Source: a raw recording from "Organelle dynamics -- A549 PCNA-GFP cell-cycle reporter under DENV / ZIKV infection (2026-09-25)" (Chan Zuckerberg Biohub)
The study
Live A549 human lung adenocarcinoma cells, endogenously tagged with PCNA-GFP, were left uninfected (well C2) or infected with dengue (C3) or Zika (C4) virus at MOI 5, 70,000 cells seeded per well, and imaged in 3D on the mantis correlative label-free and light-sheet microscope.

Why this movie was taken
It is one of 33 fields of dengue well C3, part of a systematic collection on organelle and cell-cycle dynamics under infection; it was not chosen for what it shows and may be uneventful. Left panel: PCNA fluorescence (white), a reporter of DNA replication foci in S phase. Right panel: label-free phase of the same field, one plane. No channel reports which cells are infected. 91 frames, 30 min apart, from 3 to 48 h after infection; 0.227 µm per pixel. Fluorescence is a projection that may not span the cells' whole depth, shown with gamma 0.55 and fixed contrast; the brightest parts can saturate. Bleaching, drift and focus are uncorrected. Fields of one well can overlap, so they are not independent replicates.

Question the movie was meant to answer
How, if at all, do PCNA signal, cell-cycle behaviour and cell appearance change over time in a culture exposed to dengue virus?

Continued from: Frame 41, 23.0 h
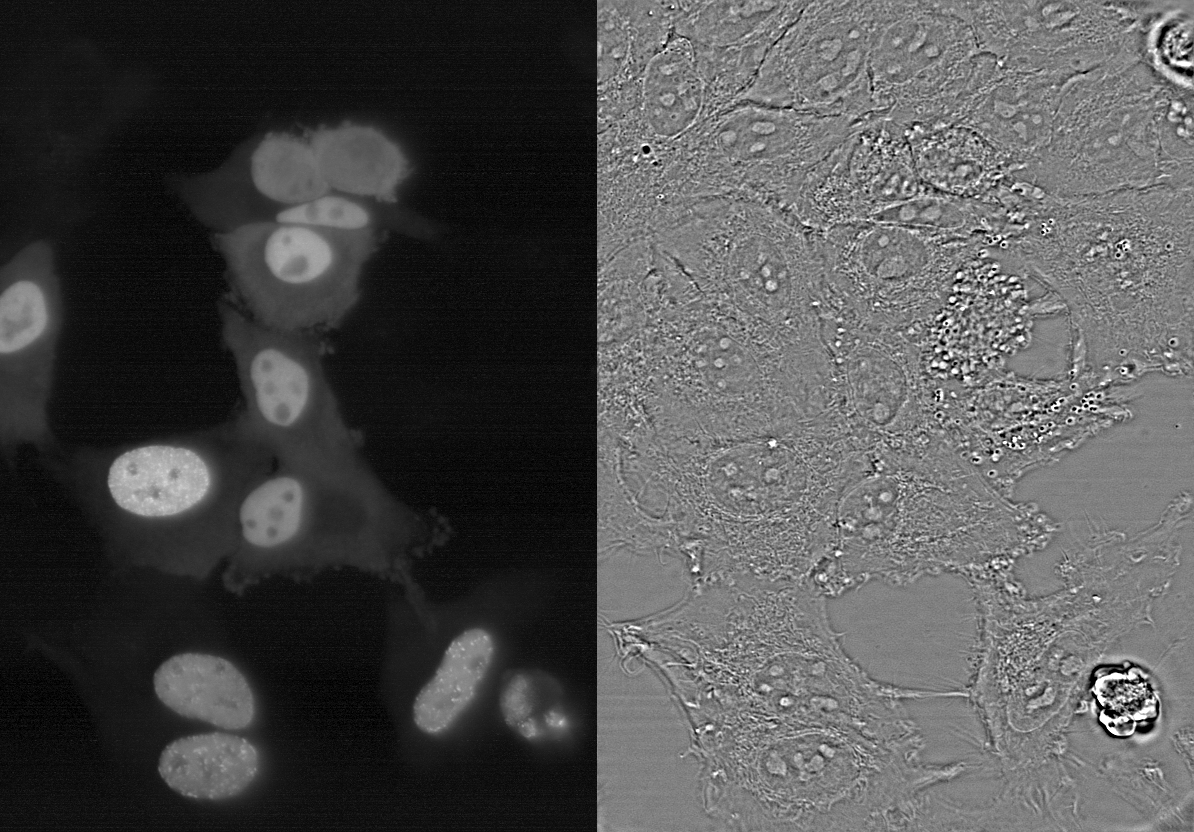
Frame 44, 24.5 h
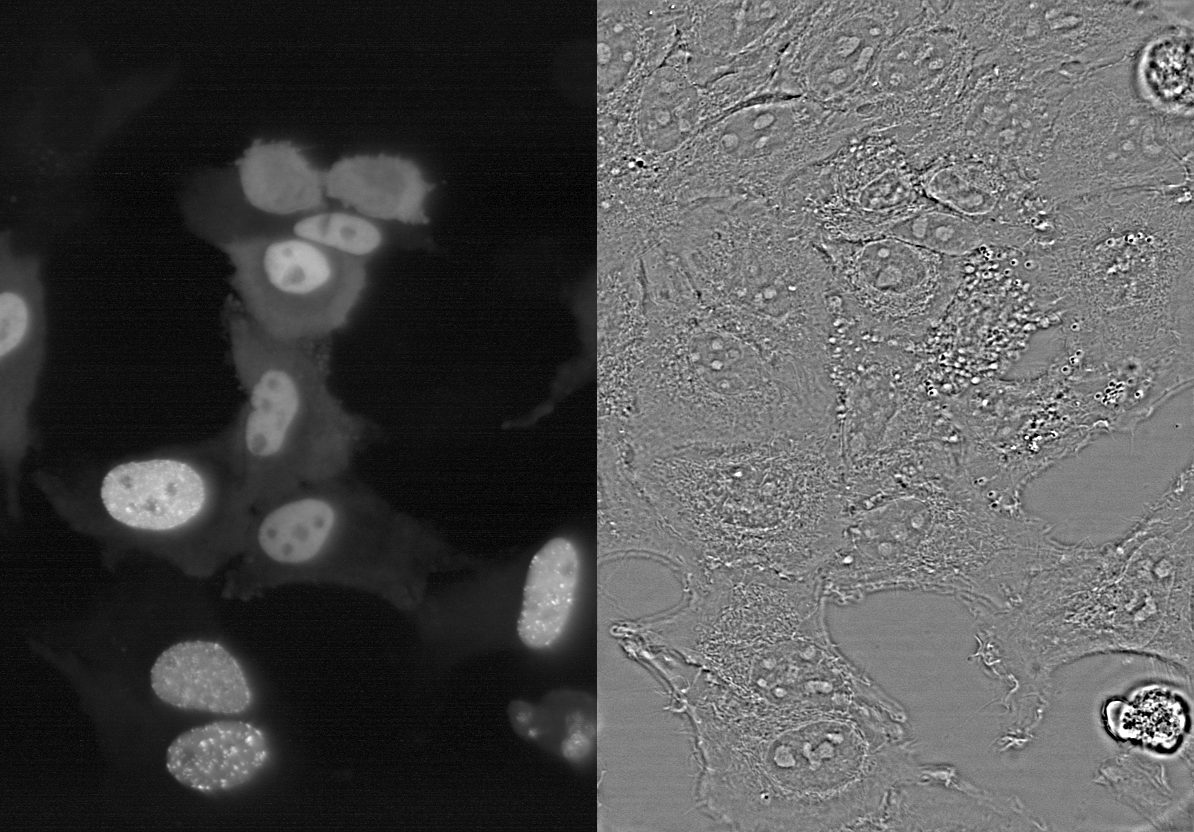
The two lowest nuclei are still copying DNA, and the surviving lower-right cell is moving on through S phase. In the lowest nucleus, PCNA gathers into coarse, bright, scattered foci by 24.5 h, fitting late replication. Its neighbour again shows fine foci and a beaded rim by 24.0–24.5 h, which fits forks in peripheral chromatin; it had not left S, and its near-smooth phase was perhaps partly a focus effect. It entered S near 9 h, so its S phase has run about 15 h. The large left nucleus remains in S after 14 h. Uninfected cells of this experiment took about 13.5–16.5 h, so neither S phase is clearly slow.

The survivor migrates away from its dead neighbour, leaving a retracting tail, and meets the G1 cell beside it by 24.0 h. Its foci persist meanwhile, so movement does not interrupt replication. The dead cell's PCNA-containing clumps spread into separate lobes, consistent with continuing apoptotic fragmentation.

The 18 h daughters separate and show nucleoli in phase, yet their PCNA is still nearly even between nucleus and cytoplasm 6.5 h after division. Weak nuclear import or retention is possible; thick overlying cytoplasm could also mask recovery.

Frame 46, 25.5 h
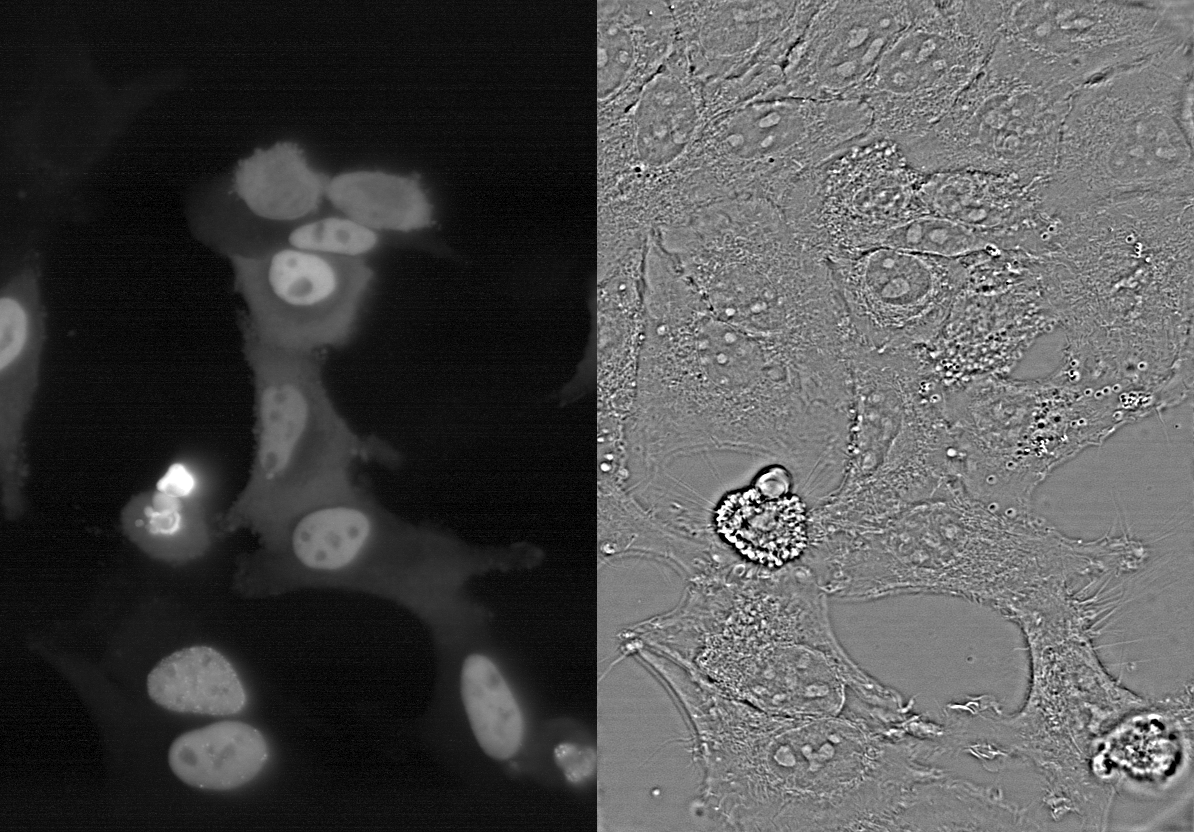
A cell has now died while clearly copying its DNA. The large left cell, about 14.5 h into S, contracts within half an hour: by 25.0 h its margin is blebbed, yet its smaller nucleus stays whole with bright PCNA. By 25.5 h it is a small round body whose nucleus has collapsed into very bright clumps, with weaker PCNA in the surrounding cytoplasm. This order fits apoptosis: cortical contraction, then nuclear condensation and fragmentation. The brightening probably reflects compaction, not new clamp loading. An S phase of this length also occurs in uninfected cells here, so duration alone is no sign of replication stress, and one death in S cannot implicate dengue.

Other cells finish replication. The lowest nucleus loses most coarse foci by 25.0 h and keeps only a few, at least 18 h after it first showed foci, while its neighbour retains faint fine foci. The migrating survivor still has foci at 25.0 h but is smooth at 25.5 h, so it has probably entered G2. The elongated G1 nucleus stands out less from its cytoplasm, perhaps through PCNA redistribution or cell thickening.

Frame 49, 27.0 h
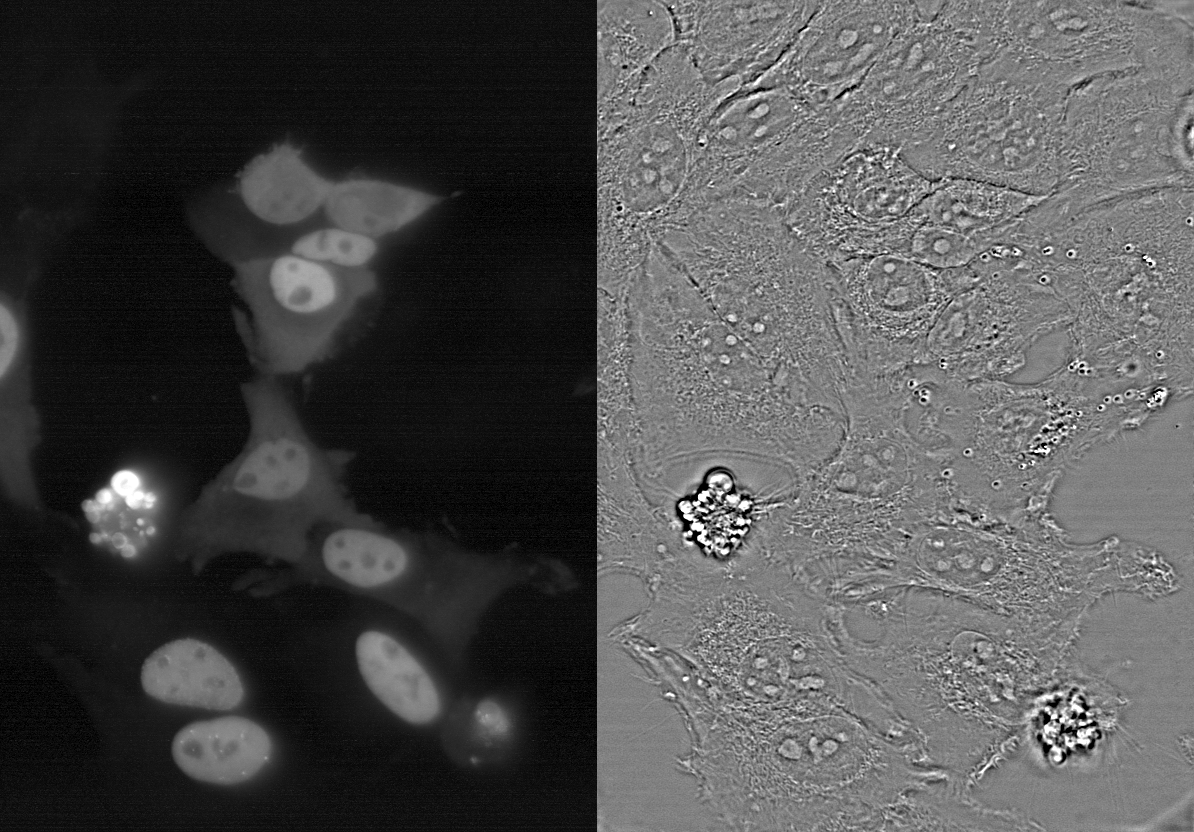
The dead left cell has gone on to fragment. Its collapsed nuclear mass breaks into many separate PCNA-bright spheres, some ring-like, between 26.0 and 26.5 h, while the weaker PCNA around them fades and phase shows a tight cluster of small bodies. This strengthens the apoptotic reading. The fading could mean packaging into bodies or leakage through failing membranes.

The lower-right survivor reverses direction: it sends a protrusion into the cell-free gap by 26.5 h and has largely closed it by 27.0 h. Its dead neighbour travels with it, so the corpse is probably still attached. The survivor's nucleus stays smooth without rounding, compatible with G2.

Replication is ending in the lowest pair: one nucleus keeps a few small rim foci, and the other's fine foci fade to almost nothing by 27.0 h, about 18 h after it entered S. Both S phases are a little longer than those followed in uninfected wells, but two adjacent cells are too few to call replication slowed. The elongated G1 cell's nucleus broadens as its cytoplasm spreads, without foci. One 18 h daughter extends a pointed process; both still show weak nuclear PCNA enrichment, so motility recovers before PCNA distribution. No new death or division appears.

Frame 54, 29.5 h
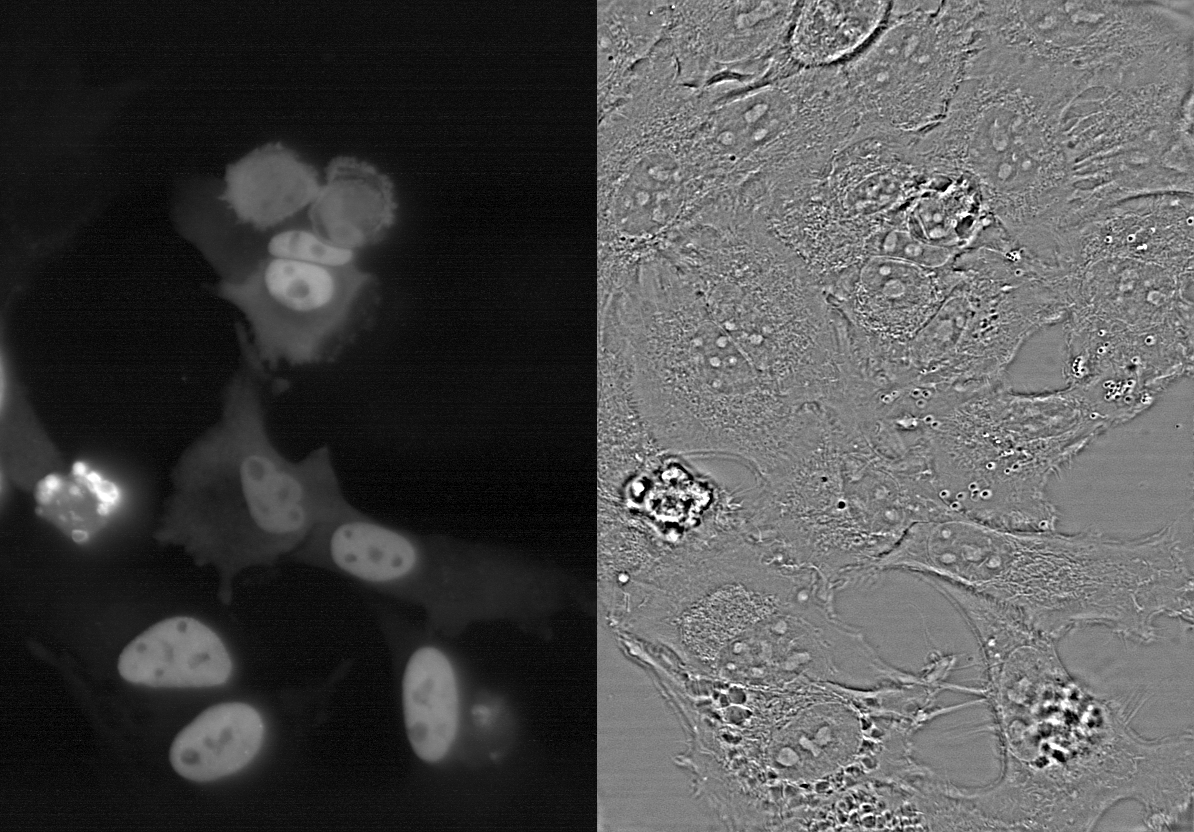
Two cells now show signs of stress, while replication finishes around them. The lowest cell fills with vacuole-like bodies around its nucleus from 28.0 h, and they enlarge by 29.5 h. The nucleus stays intact with a few rim PCNA foci, so this does not look like apoptosis so far. Swollen endosomes or ER could produce it. Dengue remodels ER, but infection is unmarked here, so the cause is open.

One 18 h daughter retracts its pointed process at 28.5 h, and by 29.5 h it is round and covered in PCNA-containing blebs. Its earlier recovery of motility was therefore not lasting. The nucleus shows no clumping yet, so contractility fits as well as early death.

The lowest cell's neighbour has stayed smooth since about 27 h, consistent with G2. The lower-right survivor rotates its nucleus but has not divided at least 4 h after its foci disappeared. That is longer than the earlier G2s here, yet uninfected cells of this experiment took from 1.5 to about 5 h, so a delay is not established. An untagged cell at the top rounds at 29.5 h, probably entering mitosis.

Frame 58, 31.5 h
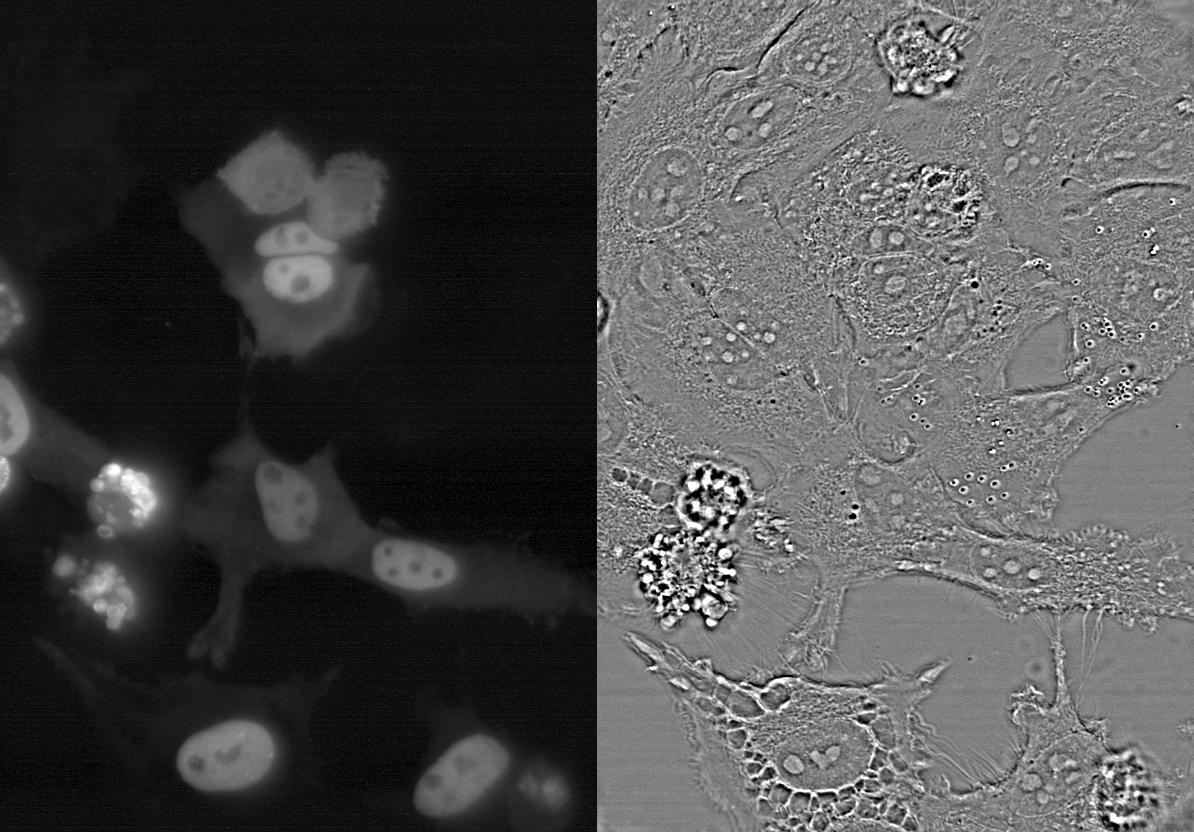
A third PCNA-tagged cell has died, this time after replication: the vacuolated cell's neighbour keeps a smooth, intact nucleus until 31.0 h, about four hours after losing its foci. By 31.5 h that nucleus is gone, and a blebbed body with bright PCNA clumps lies against the older corpse. Such abrupt contraction and fragmentation fits apoptosis, probably from G2, so tagged-cell death is not confined to S phase.

At the top, two untagged cells have different fates. The one that rounded at 29.5 h is flat again by 30.0 h, with a re-formed nucleus of small nucleoli by 31.0 h, so it probably divided. The spread cell beside it collapses into a blebbed cluster on retraction fibres by 30.0 h and stays one, so it probably died.

At the left edge, a tagged nucleus with rim and interior foci appears beside a smooth G1 nucleus from about 30 h, so replication continues. A corpse with PCNA specks enters above them.

The lowest cell's vacuoles swell into a foam around its nucleus, which remains whole with a few PCNA spots at its rim. The elongated cell lengthens a forked process toward the vacated space. The lower-right survivor has still not divided at least six hours after losing foci, beyond the G2s seen in uninfected cells here, so a G2 delay is now likely. The blebbing daughter stays rounded without PCNA clumping.

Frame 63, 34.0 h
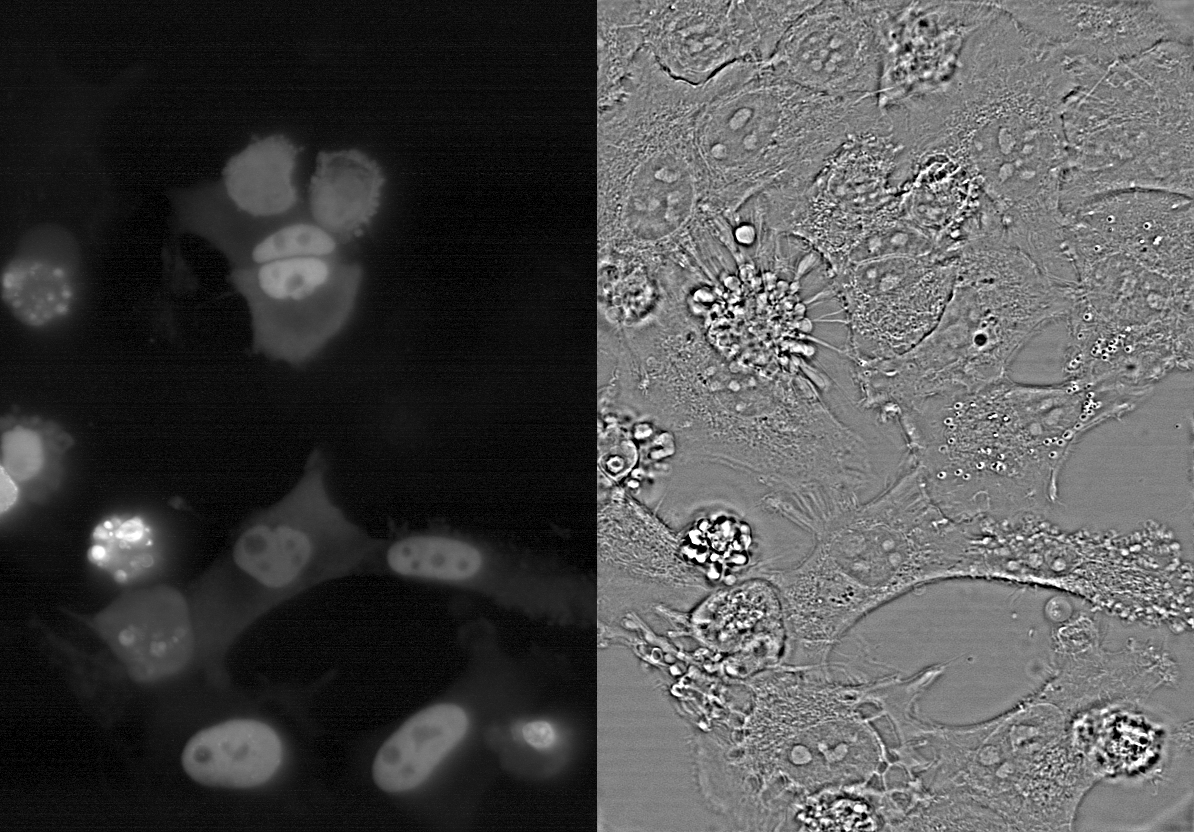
Death is spreading to more cells, and the older corpses are breaking down. The cell with the smooth nucleus at the left edge contracts and blebs between 32.5 and 33.0 h. It can be followed back to the 9.5 h division, so it had spent about 23 h in G1 without gaining foci. Its nuclear PCNA is still unfragmented at 34.0 h, so this looks like early death but is not certain. The separate nucleus touching it still has PCNA foci along its rim, so at least one tagged cell is finishing S. Above the centre, a large untagged cell spread at 33.5 h is a cluster of big blebs on retraction fibres by 34.0 h, which fits apoptosis better than mitosis. Another untagged cell at the top, rounded with a cleft at 32.5 h, is flat with a re-formed nucleus by 33.5 h and probably divided.

The corpse from 31.5 h swells from 32.5 h: its PCNA clumps dim within a diffuse pool and its phase contrast softens. That suggests secondary necrosis, with no phagocyte clearing it.

The lowest cell's vacuoles partly collapse while its nucleus stays whole with only faint rim specks. Vacuolation was therefore partly reversible, and replication has probably finished. The lower-right survivor remains undivided at least 8.5 h after losing foci, so G2 delay or arrest is increasingly likely. Both 18 h daughters are now compact and blebbed, without PCNA clumping. Infection remains unmarked, so dengue cannot be assigned as the cause.

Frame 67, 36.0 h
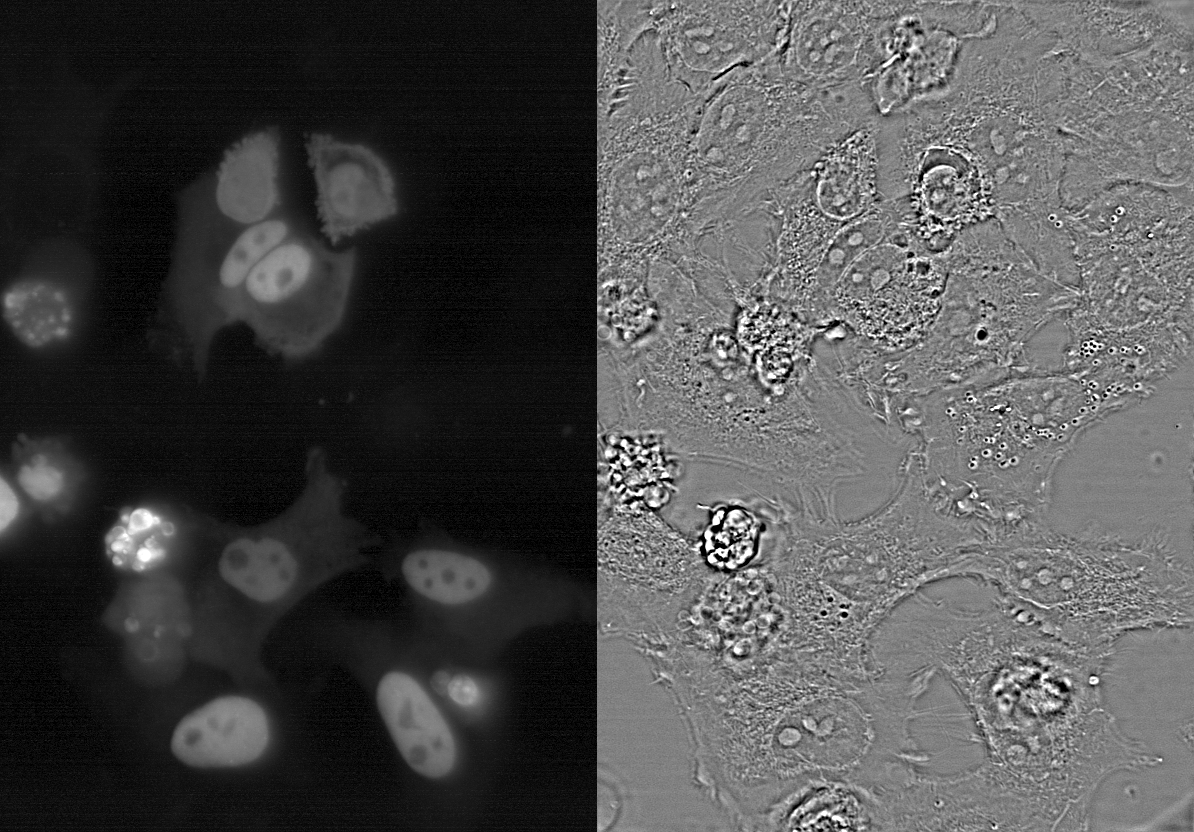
Several stressed survivors recover shape while DNA replication in tagged cells appears to pause. The left-edge nucleus that still had rim foci at 34.0 h is smooth by about 35.5 h, so it has probably finished S, and no intact tagged nucleus now has clear PCNA foci. The lowest cell loses most remaining vacuoles and spreads, so its vacuolation was survivable so far. The elongated G1 cell flattens and its nucleus broadens. Both 18 h daughters become less rounded by 36.0 h, but one gains a large crescent-shaped vacuole beside its nucleus, so its recovery is partial.

The contracted left-edge cell's PCNA mass becomes lobed and shrinks as its body breaks into small lobes, strengthening apoptosis. The large untagged cell collapses into a compact cluster by 34.5 h and stays so, confirming death rather than mitosis. The 31.5 h corpse dims further and loses its smooth outline, consistent with membrane failure.

The lower-right survivor spreads as the attached corpse comes to overlap it; engulfment is possible but unproven. At least 10.5 h without foci or division, about twice the longest G2 followed in uninfected cells here, favours sustained G2 arrest. The cells in G1 also show no new S entry. A dengue effect remains untested within this field.

